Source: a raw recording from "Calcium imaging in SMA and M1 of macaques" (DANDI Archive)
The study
The authors put gradient-index lenses and the calcium indicator GCaMP6f into the supplementary motor area (SMA) or primary motor cortex (M1) of four rhesus macaques, and imaged deep-layer neurons, mainly projection neurons, with a head-mounted one-photon miniscope at rest or during arm reaching to touchscreen targets for reward.

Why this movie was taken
It is one of many recordings collected to compare activity across conditions and areas. Here: SMA of awake male macaque U, 4 years old, in a reaching session; reach times are not in the file. GCaMP6f brightens as calcium rises with firing. Left: raw fluorescence, mostly out-of-focus glow. Right: same field, band-passed dF/F above each pixel's 25th percentile in the clip, black 0 to white +1.8%; fine speckle is noise, and tissue movement can outline vessels or steady spots. The clip runs 0 to 29.8 s (150 frames, each averaging 2 raw frames taken at 10 Hz), pixels binned 4x4. It is a short excerpt placed around one randomly chosen event from the authors' table, so it may be uneventful. Motion and bleaching were not corrected; scale is not recorded; the view may be rotated or mirrored.

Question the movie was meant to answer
Which SMA neurons are active during a reaching session, when, and is their activity related in time?

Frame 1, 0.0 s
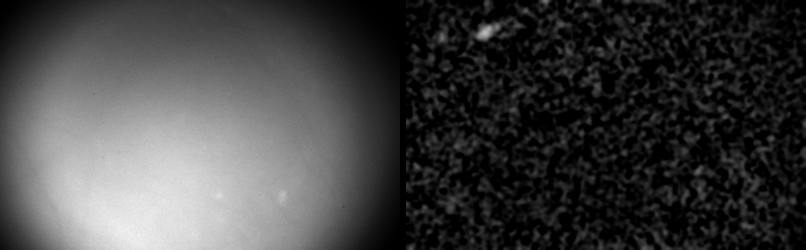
Deep-layer SMA neurons, mostly projection cells that send output to M1, striatum, brainstem or spinal cord, are being watched while the monkey is awake in a reaching session. In other work, SMA neurons fire around the planning, initiation and sequencing of movements, driven by other cortical areas and by basal ganglia output relayed through thalamus. Spikes open voltage-gated calcium channels, calcium binds GCaMP6f, and the cell brightens within a few hundred milliseconds, then dims more slowly as pumps and buffers clear it. Each transient therefore reports a spike or, more likely, a burst, smeared in time. The experiment asks which cells do this, when, and whether they do it together.

At this moment the population looks mostly quiet. One compact source near the field's edge stands well above its own baseline, probably a soma already carrying raised calcium from firing at or before the clip's start; a fainter neighbour may be active too, but barely exceeds the noise. Two other spots, bright in raw fluorescence on the opposite side, show no matching rise, so they are probably strongly expressing or calcium-loaded cells at their usual level. Motion could mimic a steady spot, so a decay in the edge source would strengthen the neuronal reading.

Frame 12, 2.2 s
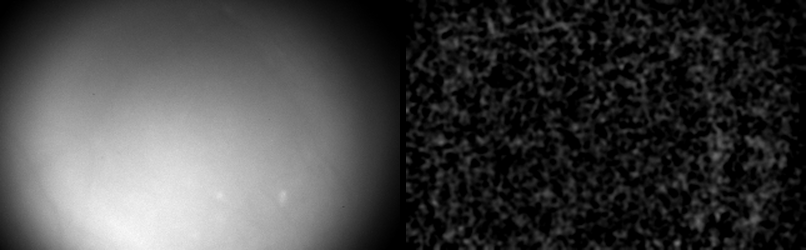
The neuron near the field's edge is clearing its calcium. Its signal is weaker by 0.4 s, faint at 0.8 s and lost in the noise from about 1.2 s, while the raw spots on the opposite side hold steady. A stepwise fall over roughly a second, with no rebound, fits pumps and buffers lowering calcium and GCaMP6f releasing it after a burst that ended at or before the clip's start. It also makes a fixed motion artefact less likely, though a slow tissue shift is not excluded. The cell has probably stopped bursting; sparse single spikes could go undetected here.

No other cell takes over. The possible neighbour is gone too, but it was too faint to say the two fired together. A weak, patchy brightening on the far side at 2.2 s has no compact, soma-like centre and barely exceeds the flicker, so it could be diffuse neuropil signal, slight movement or noise. The two strongly fluorescent cells still show no transient.

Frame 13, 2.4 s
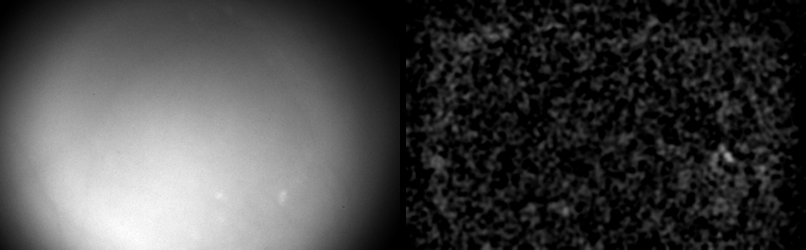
Blood is probably moving through a capillary on the strongly fluorescent cells' side; no new neuron can be called active. The compact source at 2.4 s lies on a line along which a short bright streak had already slid toward the field's margin between 1.6 and 1.8 s, and at 2.2 s the spot itself was no brighter than its surroundings. A soma loads with calcium and clears it in one place, whereas a gap between light-absorbing red cells carries a brief bright patch along the vessel. A fast calcium transient cannot be excluded from one frame; it would have to stay put and fade over several hundred milliseconds.

The whole field is also brightening: the out-of-focus glow is about 4% above its level at 2.0 s. Widespread neuropil activity could do this, but so could changes in blood volume, focus or light level. The first active cell stays quiet, and the two strongly fluorescent cells show no local transient, so there is no sign of joint firing.

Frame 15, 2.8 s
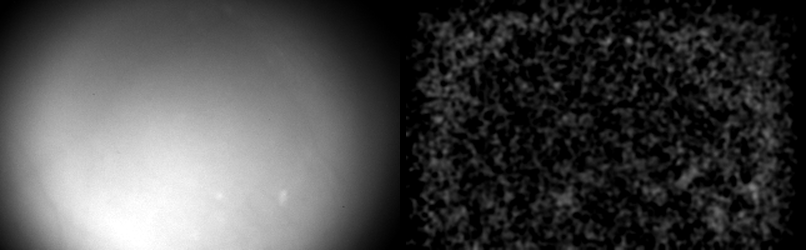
A neuron beyond the more elongated strongly fluorescent cell, toward the margin, is probably starting to take up calcium. A soft, rounded patch appears there at 2.6 s and is still raised at 2.8 s in the same place, about 0.4% above its surroundings, which suits a few early spikes or an out-of-focus soma. It remains weak, so a decay in place is needed to confirm firing.

The bright spot of 2.4 s behaves differently: it has moved along its line toward the margin at 2.6 s and farther at 2.8 s. Calcium in a soma does not travel, so blood moving through a capillary explains it better. Another patch, beside the elongated cell and next to a dark band, is also raised at 2.6 and 2.8 s; a second neuron, neuropil or a vessel edge could produce it.

Meanwhile the glow over the whole field has risen by about 8% since 2.0 s, and the two strongly fluorescent cells have brightened by a similar fraction. A shared change in light, focus or blood absorption is therefore likelier than a calcium transient in either cell, though widespread neuropil activity is not excluded. The first cell remains silent.

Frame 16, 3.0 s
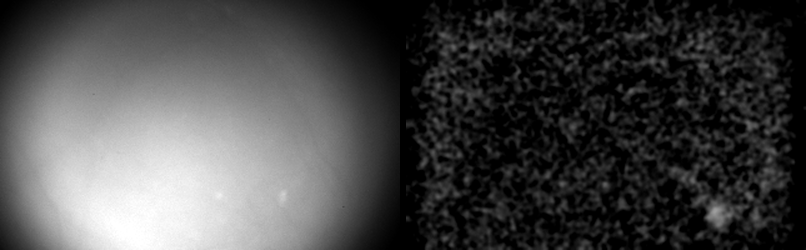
A neuron has probably just fired a burst in SMA, on the same side as the two strongly fluorescent cells but separate from both. A compact, rounded source, far broader and brighter than the speckle, now stands out where a weaker patch lay at 2.6 and 2.8 s. Calcium has therefore probably been entering for at least 0.4 s, as expected when several spikes open voltage-gated channels and GCaMP6f integrates the incoming calcium. Its blurred outline suggests a soma slightly out of focus, perhaps with nearby dendrites.

The evidence is better than for the moving spot of 2.4 s, because this source stays in place and the neighbouring bright cells shift by far less than a soma's width. It coincides with the peak of the field-wide glow, roughly 8% above 2.0 s, but it rises locally above that glow. The overlap could mean that the cell fired during broader network activity, or it could be chance if the glow reflects light, focus or blood changes. Slow decay over the next second would support firing. The first active cell stays silent, and no link to a reach can be tested.

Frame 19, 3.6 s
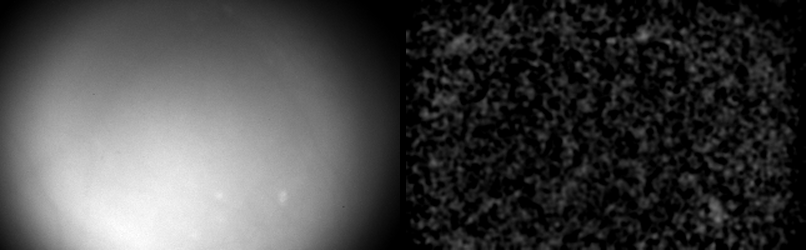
The neuron that lit up at 3.0 s is now clearing its calcium, which strengthens the reading that it fired a burst. Its signal keeps a bright core at 3.2 s, drops clearly by 3.4 s and is a fainter patch at 3.6 s, in the same place throughout. A rise spread over about 0.6 to 0.8 s, followed by a fall over at least 0.4 s, suggests several spikes rather than one sharp volley, after which pumps and buffers lower calcium and the indicator releases it. The main burst was probably over by about 3.2 s, although later spikes could be hidden in the decay. The field-wide glow is subsiding at the same time, so the cell may have fired during a broader change, but the strongly fluorescent cells hold their places without a transient of their own, and sideways tissue movement is an unlikely cause.

At 3.6 s, faint patches appear on the opposite side of the field. They barely exceed the flicker, so neither can be called a neuron firing, and neither lies where the first cell was. Joint activity remains unsupported.

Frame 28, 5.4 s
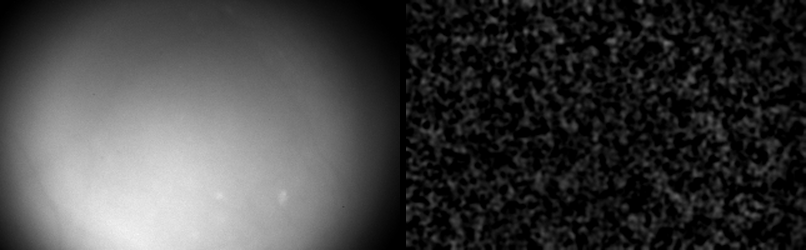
The neuron that fired around 3.0 s is slowly clearing most of its calcium, and the imaged SMA population is becoming quiet again. Its compact signal breaks up by 4.0 s, but averaged over the cell it is still raised, at about 0.3 to 0.4%, from 4.2 to 4.6 s, with a weak remnant near 5.4 s. The fall follows a time constant of roughly 1.2 s, slower than the first cell's 0.6 s. That suits pumps and buffers working through a larger calcium load, or a few late spikes replacing some of it. The field-wide glow also falls back over these seconds.

No other neuron shows a convincing transient. A streak at 4.2 s lies along the line where a bright patch moved at 2.4 to 2.8 s, and more follow there, so blood flow in that capillary explains it better than firing. A mid-field patch at 4.2 s and paired spots at 4.4 s fade before forming a stable soma. The two strongly fluorescent cells stay at their usual level. So far, the two likely active neurons fired at separate times, though sparse spikes would be missed: in mouse cortex, population imaging typically detects fewer than a tenth of single spikes [PMC8060029].

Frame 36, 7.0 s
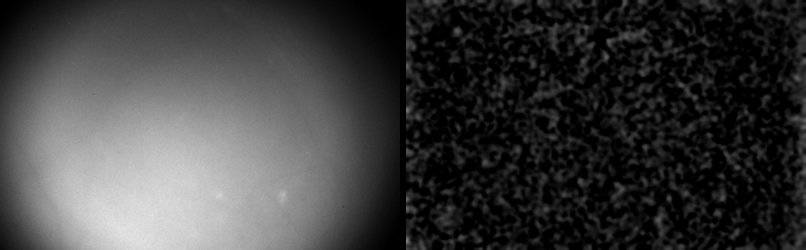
The imaged SMA neurons stay mostly quiet, and neither previously active cell shows a convincing second burst. A small source near the edge, midway along the field and well apart from both active cells, looks clearest at 5.6 and 6.2 s, but its site has been slightly raised since the clip began. It shows no discrete rise and decay, so it is poor evidence of spikes; steady vessel or tissue contrast is likelier.

Curved streaks at 5.6 and 6.0 s lie on or beside the capillary path seen earlier, and a bright patch there at 5.8 s is moving along it toward the margin. Blood flow fits better than dendritic calcium. The dim margin brightens broadly by 7.0 s while the glow over the whole field falls to its lowest level so far; such a change in overall light is unlike one neuron's transient, and the tissue itself has hardly moved. A very weak haze is just appearing at the opposite corner of the field by 7.0 s, too faint to call activity yet. The two strongly fluorescent cells remain at their usual level, and nothing supports joint firing.

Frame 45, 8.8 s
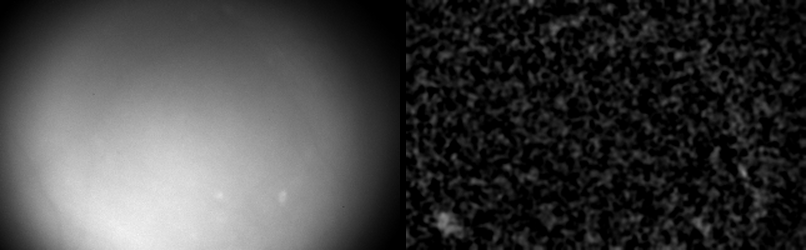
A neuron near the field's edge, on the side away from the two strongly fluorescent cells, has probably fired a burst or a short run of spikes. Only weak haze lies there from 7.0 to 7.6 s; a patch emerges at 8.0 s, strengthens through 8.2 s to a bright core at 8.4 s, and remains at 8.8 s. The slow start suggests a few early spikes, and the steeper climb over about 0.4 s suggests calcium entering faster than pumps remove it, with GCaMP6f integrating the spikes. The cell sits at the opposite corner of that side from the first active cell, many soma widths away, so this is a third neuron and not the first one firing again. Decay in place would strengthen the reading.

On the opposite side, thin diagonal streaks appear at 7.2 s and from 8.0 s, always shifting toward the margin along the same line. Red cells and the gaps between them passing through a capillary explain this better than a soma's transient or dendritic calcium. The strongly fluorescent cells show no transient, and joint firing remains unsupported.

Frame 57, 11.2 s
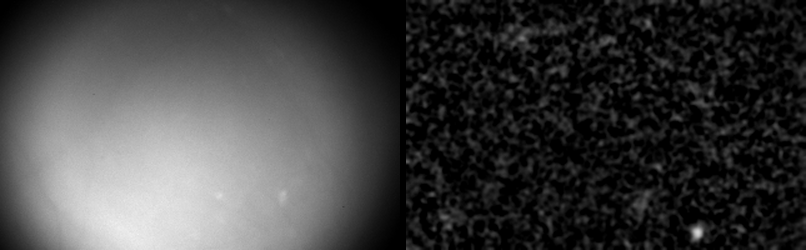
Another neuron has probably just fired a strong burst as the edge neuron winds down. The new source lies near the margin on the strongly fluorescent cells' side, separate from both. It is barely raised at 10.4 s, clear at 10.6 s, peaks at 10.8 s and is slightly weaker at 11.2 s. That fits a burst that quickly loaded the soma with calcium, then slowed or stopped. Its centre lies about two soma widths from the cell that fired around 3.0 s, so it is a separate neighbour.

The edge neuron stayed raised through 9.8 s and weakened from 10.0 s, but about half its signal remains at 10.8 to 11.0 s. This long plateau suggests repeated spiking that kept replacing cleared calcium. Its in-place decay supports firing. The two onsets are over 2 s apart, so these cells look sequential, with the second starting during the first one's recovery.

A faint patch between the strongly fluorescent cells appears with the new source from 10.6 to 10.8 s and persists. Weak co-activation is therefore possible, though neuropil could explain it. A diffuse patch also appears on the far side, not far from the first active cell. A small spot beside the capillary, growing at one site from 9.6 to 10.6 s, is equally uncertain.

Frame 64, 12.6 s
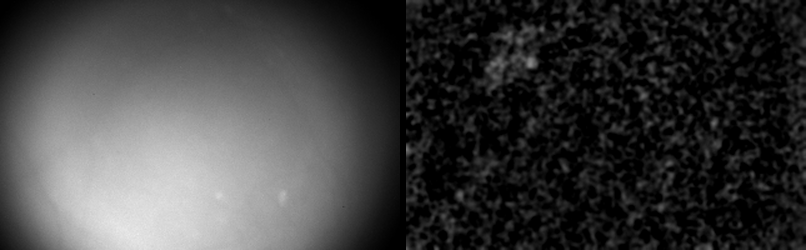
The neuron near the margin has stopped its burst and is clearing calcium. Its signal stays strong at 11.4 s, weakens in place by 11.6 s and falls into the flicker by 12.0 s, with faint traces until 12.4 s, a time constant of about 1.1 s. This supports the firing reading. The patch between the two strongly fluorescent cells peaks at 11.4 s, spreads and softens at 11.6 s, and is nearly gone by 12.0 s. It began and ended with the margin neuron, so co-activation is more plausible than before, but its diffuse outline also fits neuropil.

On the opposite side, two sites deserve separating. A diffuse patch near the edge, present from about 10.8 s and strongest near 11.6 to 12.0 s, may be an out-of-focus neuron or neuropil active at about the same time as the margin pair. A different source, farther from the edge, climbs abruptly between 12.2 and 12.4 s and holds its place at 12.6 s, so another neuron has probably begun to fire; haze around it may include out-of-focus neighbours. An elongated spot at 11.4 s slides along the capillary path at 11.6 s and is farther on by 11.8 s, as moving blood would.

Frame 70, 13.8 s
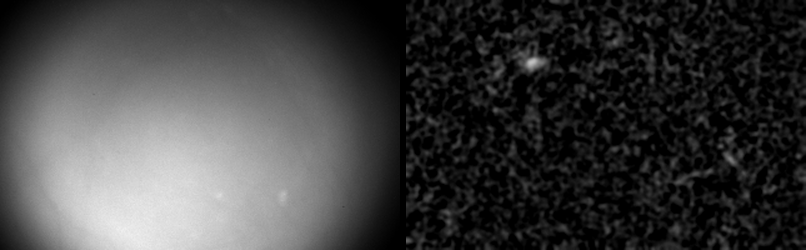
A neuron on the side away from the two strongly fluorescent cells is now probably firing repeatedly, which upgrades the candidate of 12.4 to 12.6 s. Its core holds one place, peaks near 13.4 s and stays bright through 13.8 s. A rise lasting over a second suggests further spikes keep admitting calcium faster than pumps remove it, rather than one brief burst. The compact core outlasts the surrounding haze, so broad neuropil activity is a poorer explanation.

A close neighbour has probably been active with it. A second source, more than two soma widths away, jumps at 12.8 s, about 0.4 s after the first, then falls to roughly half by 13.8 s while the first cell stays high. These different time courses favour two cells over one cell and its dendrites, although out-of-focus neuropil could still contribute. Two nearby neurons overlapping in this way may share input, but the slow indicator cannot establish the order of their spikes.

Across the field, a spot at 13.0 s moves along the capillary by 13.2 and 13.4 s, and thin streaks follow, fitting blood flow better than a soma. The strongly fluorescent cells show no transient.

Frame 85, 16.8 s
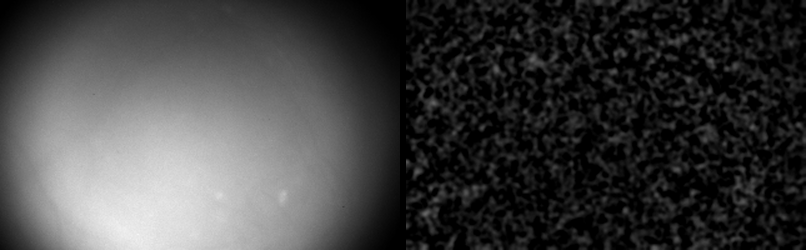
The neuron that was firing repeatedly has wound down and cleared most of its calcium. Its core holds a plateau until about 15.0 s, weakens in place, is faint by 15.8 to 16.4 s, and is nearly lost in the flicker at 16.8 s. The fall has a time constant of about 2 s, slower than the roughly one-second clearance of most earlier cells, so firing probably tapered, with occasional spikes replacing some calcium, although a larger calcium load could also slow recovery. The in-place decay strengthens the firing reading. The close neighbour never fully settles: it is raised again at 14.6 to 14.8 s and clearly from 15.6 to 16.0 s, about half its earlier peak. It probably fired again while the first cell was declining, which makes it look like a separate neuron rather than that cell's dendrites.

Across the field, a bright streak slides along the capillary from 14.8 s, through 15.0 and 15.2 s, and leaves toward the margin by 15.8 s, covering more than a soma's width every 0.2 s. Moving blood is far likelier than dendritic calcium: a gap between light-absorbing red cells could briefly let more background fluorescence through. The strongly fluorescent cells stay at their usual level.

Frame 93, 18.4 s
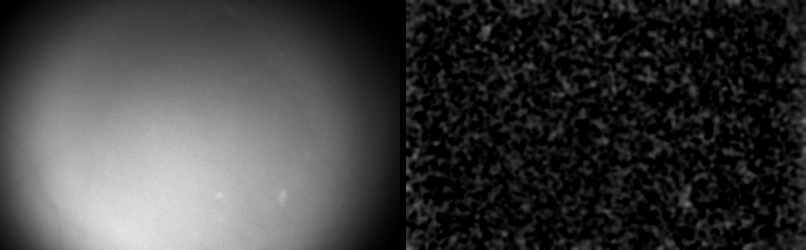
The imaged SMA neurons are mostly quiet. The cell that had been firing repeatedly shows no convincing second burst, so pumps have probably brought its calcium close to baseline.

The best candidate is the first active cell, dimming when the clip began: a small spot at its site near the far edge holds its place at 18.2 and 18.4 s, about 0.4 to 0.5% above its surroundings. The site had already been creeping up weakly since about 15 s. A few spikes admitting a little calcium would explain this, but a further rise or decay is needed to confirm firing.

At 18.4 s a faint, elongated patch also appears just beside the more elongated strongly fluorescent cell, where nothing stood out at 18.2 s. The signal averaged over the cell itself does not rise, so this is not good evidence of its first transient. The field's margin brightens in the same frame because the whole field has dimmed by about 2%, not because the tissue has visibly shifted. The patch could be noise, vessel contrast or weak neuropil. Its shared timing with the edge spot is therefore not evidence of joint firing.

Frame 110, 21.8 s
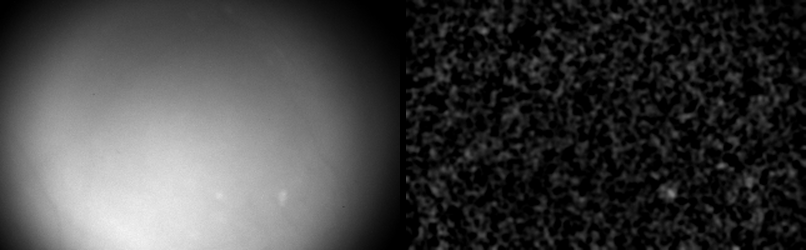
The first active cell, near the edge on the side away from the two strongly fluorescent cells, has probably fired a short run of spikes again and then cleared most of its calcium. The weak spot of 18.4 s belongs to this event: it strengthens in place by 19.0 s, peaks at 19.2 s, stays bright at 19.6 s, shrinks by 20.0 s, and is near the flicker by 20.6 to 20.8 s. The site matches the cell that was dimming at 0 s to within a small fraction of a soma's width, so one neuron is probably active repeatedly. A rise lasting about a second suggests several spikes before pumps won out.

The patch at the elongated strongly fluorescent cell stays too faint to call firing. Streaks at 19.0, 20.4 and 20.6 s lie on the capillary path and move along it, as blood would.

At 21.8 s a compact source appears between the strongly fluorescent cells, but about two soma widths from the inner patch that accompanied the margin neuron around 11 s, so it does not repeat that pairing. It may be a brief transient in another cell. The fainter patch toward the margin is another passage along the capillary, not a partner neuron.

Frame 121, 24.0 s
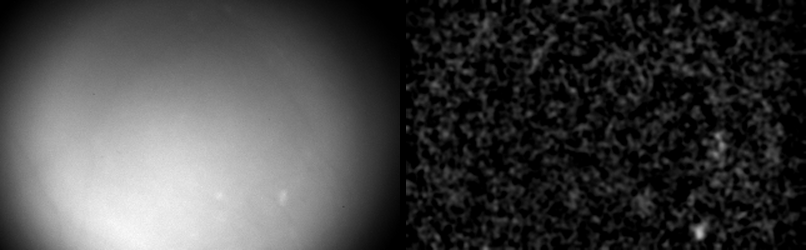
The margin neuron, on the strongly fluorescent cells' side, has probably just fired a second burst. A compact source is faintly raised at 23.8 s and stands out at 24.0 s, at the same place as the burst near 10.8 s. Calcium entry within about 0.4 s suits GCaMP6f, but an in-place decay would confirm it. The inner patch between the strongly fluorescent cells, its partner near 11 s, is also beginning to rise at 24.0 s.

Earlier in this interval the recurring edge neuron on the far side probably fired again: it jumps at 22.4 s, stays bright at 22.6 to 22.8 s, and weakens by 23.0 to 23.2 s, about 3 s after its previous peak. A weaker patch, near the cell that fired repeatedly around 13 s, is only slightly raised then.

The 21.8 s source between the strongly fluorescent cells was raised from about 21.6 to 22.0 s and gone by 22.2 s, so a small transient is possible but unproven. A spot at 22.6 s slides along the capillary by 22.8 s, fitting blood flow. An irregular patch beside that capillary at 24.0 s could be a second neuron, neuropil or a vessel edge.

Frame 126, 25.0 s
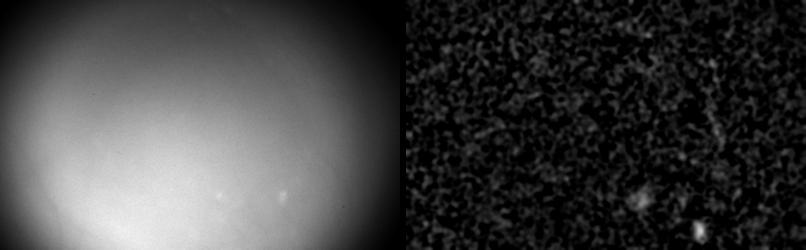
Two SMA neurons are now probably active together, the best evidence of joint firing so far. The margin neuron stays bright and compact in place from 24.0 through 25.0 s, strongest near 24.6 s, so further spikes probably keep admitting calcium against clearance; this persistence supports firing even before a full decay.

A second, broader source between the two strongly fluorescent cells is only hinted at by 24.0 s, rises through 24.2 s, peaks around 24.4 to 24.6 s, then softens by 25.0 s. Its blurred outline suggests an out-of-focus soma, perhaps with dendrites or neuropil. It follows the margin neuron by about 0.2 to 0.4 s, but slow, noisy signals cannot establish spike order. The same pairing appeared near 11 s, so shared input is plausible, though two overlaps could be chance.

The irregular patch at 24.0 s breaks up and shifts, and a thin streak lies near its site at 25.0 s, better fitting a vessel than the co-active neuron I had suggested.

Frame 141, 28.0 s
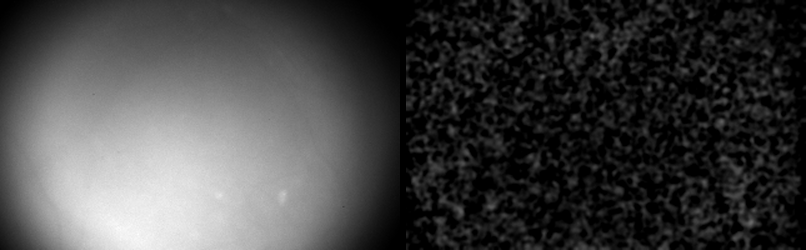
The two SMA neurons stay active together for over two seconds, then fall quiet almost together, which strengthens the case for joint firing. Both dip partly after their peaks near 24.6 s, and both strengthen again late: the margin neuron jumps at 26.2 s after weakening to about half by 26.0 s, and the inner neuron, between the two strongly fluorescent cells, is bright again at 26.4 s. A second round of spikes shared by the pair is the simplest explanation for this late rise.

After 26.4 s both decline with a time constant close to 1 s. By 27.0 s only weak signals remain; the margin neuron is lost by 27.6 s and the inner one fades over the next few frames, as expected once firing stops. The tissue hardly shifts sideways during these events, and the two cells differ in strength over time, so a movement artefact is unlikely, though a focus shift could add to the joint fall. Common input or a direct connection is plausible, but a link to a reach cannot be tested.

A thin streak near the margin neuron at 27.0 s does not persist, fitting a vessel better than a dendrite. At 28.0 s no neuron stands out; the faint haze near the margin forms no soma.

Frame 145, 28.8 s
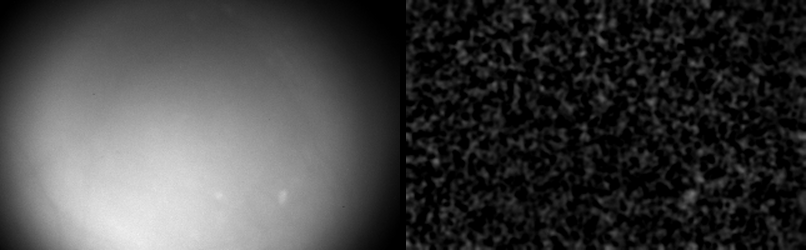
The imaged SMA neurons stay mostly quiet, and the co-active pair does not fire again, which fits a joint burst that has ended.

The possible exception is the more elongated strongly fluorescent cell. Averaged over the cell, its signal has crept up since about 21 s to roughly 0.2% above its earlier level, and at 28.8 s it steps to about 0.5%, with a small compact source on the cell itself. A few spikes admitting calcium could produce this, and it would be the best sign yet that this cell's calcium changes at all. The cell's centre does not shift, and the other strongly fluorescent cell shows no such rise, so sideways movement is a poor explanation; a slight focus change affecting one depth more than another remains possible. A slow creep is also unlike a burst, so sustained weak firing or slow calcium loading would fit better. A hold and decay in place would favour firing.

On the opposite side, a diffuse patch at 28.4 s is nearly gone by 28.6 s, too brief for a typical GCaMP6f transient.

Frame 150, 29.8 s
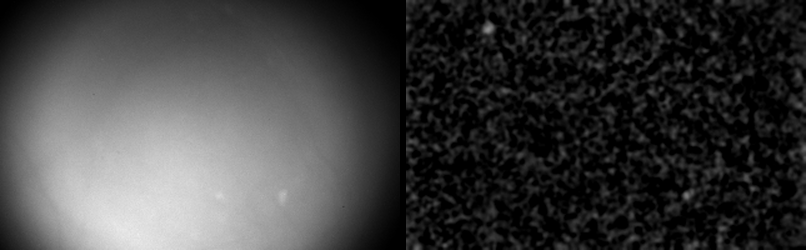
The recurring neuron near the field's edge, on the side away from the two strongly fluorescent cells, has probably begun another short run of spikes as the clip ends. Its signal is only hinted at by 29.0 s, shows at 29.2 s, dips slightly at 29.4 to 29.6 s, then strengthens to a compact core at 29.8 s. This uneven climb suggests calcium entering with a few early spikes and then more. The site matches the cell active at 0, 19 and 22.5 s, but no decay can be seen to confirm this event.

The elongated strongly fluorescent cell looks patchy from frame to frame, with its spot blurring at 29.0 s and small again by 29.8 s, yet its signal averaged over the whole cell stays about 0.3 to 0.5% raised from 28.8 s to the end. It therefore holds, but no decay is seen. Weak sustained firing, slow calcium loading or a focus change could each explain it; a discrete burst is not shown.

Short streaks nearby fit vessels. The co-active pair stays silent, leaving 24 to 26.4 s as the clearest joint activity.

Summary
SMA projection neurons help plan, start and sequence movements. Their spikes admit calcium, which brightens GCaMP6f until pumps clear it, so each transient is a slow, smeared report of firing. This population fired sparsely, with about seven probable cells active against long quiet stretches. A neuron near one edge was dimming from 0 to about 1.2 s, and the same site was active again at 18.4 to 20.6 s, at 22.4 to 23 s, and rising at 29.8 s. A cell on the strongly fluorescent cells' side rose from about 2.4 s, peaked near 3.0 s and cleared over more than two seconds. A different neuron, at the opposite corner from the recurring one, was active from about 8 s to beyond 11 s. A margin neuron and an inner neuron between the two strongly fluorescent cells were active together near 11 s and again from 24.0 to 26.4 s, fading by about 27.6 s. Two close neighbours on the far side overlapped from 12.8 s; one declined until about 17 s and the other rose again near 16 s. Bright streaks repeatedly slid one way along a single line, at least fifteen times. They report blood moving through a capillary, not spikes.

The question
The movie answers partly. It shows which sites were probably active and when, most convincingly where a compact source rose and decayed in place. Most events were sequential, but not all. The margin and inner neurons fired as a pair twice, with the inner one trailing by about 0.2 to 0.4 s when the pair began. Their traces correlate at 0.81 and re-brighten together near 26.3 s, so chance is unlikely, though two episodes are few. The source at 21.8 s lay elsewhere and is not a third pairing. The two neighbours near 13 s are a second, looser case of overlap. Sideways movement was far below a soma's width and does not explain these events; focus changes were not tested. Without reach times, no firing can be tied to movement, and single spikes and spike order remain unresolved. In mouse cortex, population imaging usually misses most single spikes [PMC8060029].

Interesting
1. One edge neuron was active at about 0, 19, 22.5 and 29.8 s. Its return at one site is fairly certain. It may be recruited once per trial or by a slow change in state, but the gaps are unequal and any rhythm is a guess. Tracking cells over the whole session, aligned to reaches and rewards, would test this. The same alignment would show whether the margin and inner pair shares a task input.

2. Clearance differed between cells: time constants were about 0.6 s for the first event, 1.0 to 1.2 s after the peaks near 3.0, 10.8 and 26.3 s, and about 2 s after 15 s. Tapering firing is likelier than slower pumping, with low to moderate confidence because the slowest fit is uncertain. Deconvolution would estimate spike timing; simultaneous electrical recording would separate the two.

3. The two strongly fluorescent cells never gave a burst-like transient. One stayed flat; the elongated one crept up by about 0.4% over the last 9 s, beyond the drift at other sites, which could be weak firing, calcium loading or a focus change. Such cells may be quiet in this behaviour or unhealthy: in other work GCaMP can perturb calcium channels and accumulate in the nucleus [PMC5904127]. The lack of bursts is fairly certain, the cause is not. Longer recordings, then histology for nuclear GCaMP, would help distinguish these.

